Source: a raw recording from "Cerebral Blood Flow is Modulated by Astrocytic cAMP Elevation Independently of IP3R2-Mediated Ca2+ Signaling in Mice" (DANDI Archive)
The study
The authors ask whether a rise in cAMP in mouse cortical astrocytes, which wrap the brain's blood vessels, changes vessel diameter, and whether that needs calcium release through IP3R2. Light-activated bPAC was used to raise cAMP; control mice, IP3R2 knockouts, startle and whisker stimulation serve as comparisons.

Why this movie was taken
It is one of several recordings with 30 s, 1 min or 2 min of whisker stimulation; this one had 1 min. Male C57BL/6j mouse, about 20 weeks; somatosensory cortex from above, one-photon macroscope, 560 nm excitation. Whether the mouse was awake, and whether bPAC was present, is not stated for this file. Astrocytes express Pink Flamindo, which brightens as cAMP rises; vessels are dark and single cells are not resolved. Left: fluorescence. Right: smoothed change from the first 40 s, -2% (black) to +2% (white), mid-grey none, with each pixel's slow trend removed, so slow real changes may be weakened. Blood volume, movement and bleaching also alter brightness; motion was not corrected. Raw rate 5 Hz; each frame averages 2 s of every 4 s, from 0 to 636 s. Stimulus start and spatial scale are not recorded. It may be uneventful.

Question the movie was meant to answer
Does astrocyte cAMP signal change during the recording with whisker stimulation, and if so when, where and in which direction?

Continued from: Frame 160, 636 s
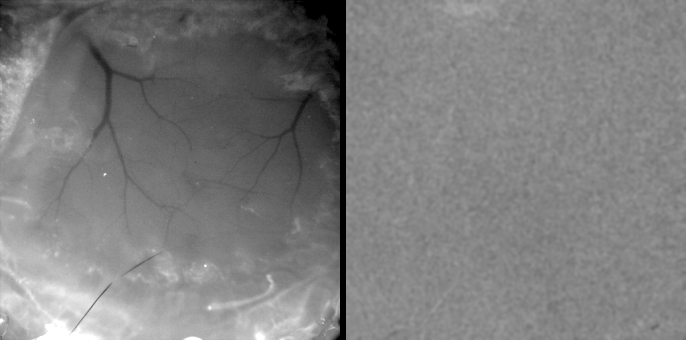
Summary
Cortical astrocytes wrap the surface vessels with endfeet and can raise cAMP when neuromodulators activate adenylyl cyclase, which would brighten Pink Flamindo. Active neurons also recruit blood, which absorbs at 560 nm and dims the tissue, so the two signals compete here.

From 0 to 64 s there was no local change, only small whole-field shifts. Between 64 and 68 s a patch between and below the two vessel trees darkened by about 0.15% relative to its surroundings, and it stayed dark until about 124 s, gone by 132 s. The larger tree brightened by about 0.2% at 68-80 s, faded by 112 s, darkened to about -0.15% at 136-140 s and recovered by about 156 s. This is probably the whisker-evoked blood response.

Tissue and margins brightened together at 84-112 s, by up to 0.5%, then rose and fell repeatedly until 636 s, with lows near 160, 208, 324, 364, 408, 508, 532 and 576 s and a late high at 616-624 s. No rise or fall lasted. Single-step jumps shared with the margins point to unsteady illumination or detection for most of these swings.

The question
The movie answers only partly. The cortex responds where and when whisker stimulation would be expected, but the response is a dimming that fits added blood better than falling cAMP. Although the stimulus start is not recorded, the patch lasts about 60 s here and about twice as long in the same mouse's two-minute recording, starting at the same moment, so stimulation probably ran from about 64 to 124 s.

I see no localised or sustained astrocyte cAMP rise. The best candidate is the whole-field brightening at 84-112 s, which falls within that window and is the longest of the recording. The five comparison recordings also brighten between 68 and 112 s, by about 0.35% on average, so something widespread may accompany stimulation. Its abrupt edges here and its equal size in the margins prevent me from calling it cAMP. Detrending can weaken slow changes, and blood could mask a small rise, so this is no proof that cAMP stayed constant.

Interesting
1. The larger tree brightened early in the patch and darkened as the patch ended, and the dark phase came a minute later in the same mouse's two-minute recording. If the tree is venous, its blood was probably better oxygenated at first and less so after stimulation stopped. Confidence is high that this is stimulus-linked and moderate for oxygenation over width. Measure vessel width and image haemoglobin at two wavelengths.

2. The tissue patch stayed dark for the whole minute while the tree's brightening faded. Blood volume in small vessels may stay raised while the oxygen surplus in the draining blood shrinks; a local cAMP dip could add to it. Confidence is moderate. Repeat trials with a barrel map and a cAMP-insensitive fluorophore.

3. Whole-field brightness rose during the inferred stimulation in all six recordings examined. Arousal-released noradrenaline could raise cAMP widely, but in other work astrocyte cAMP took 30-40 s to peak and did not rise detectably to a 10 s air puff (PMC6981284). Confidence that it is cAMP is low. Record pupil, locomotion and a fluorescent reference slide, then test a beta-adrenergic blocker.

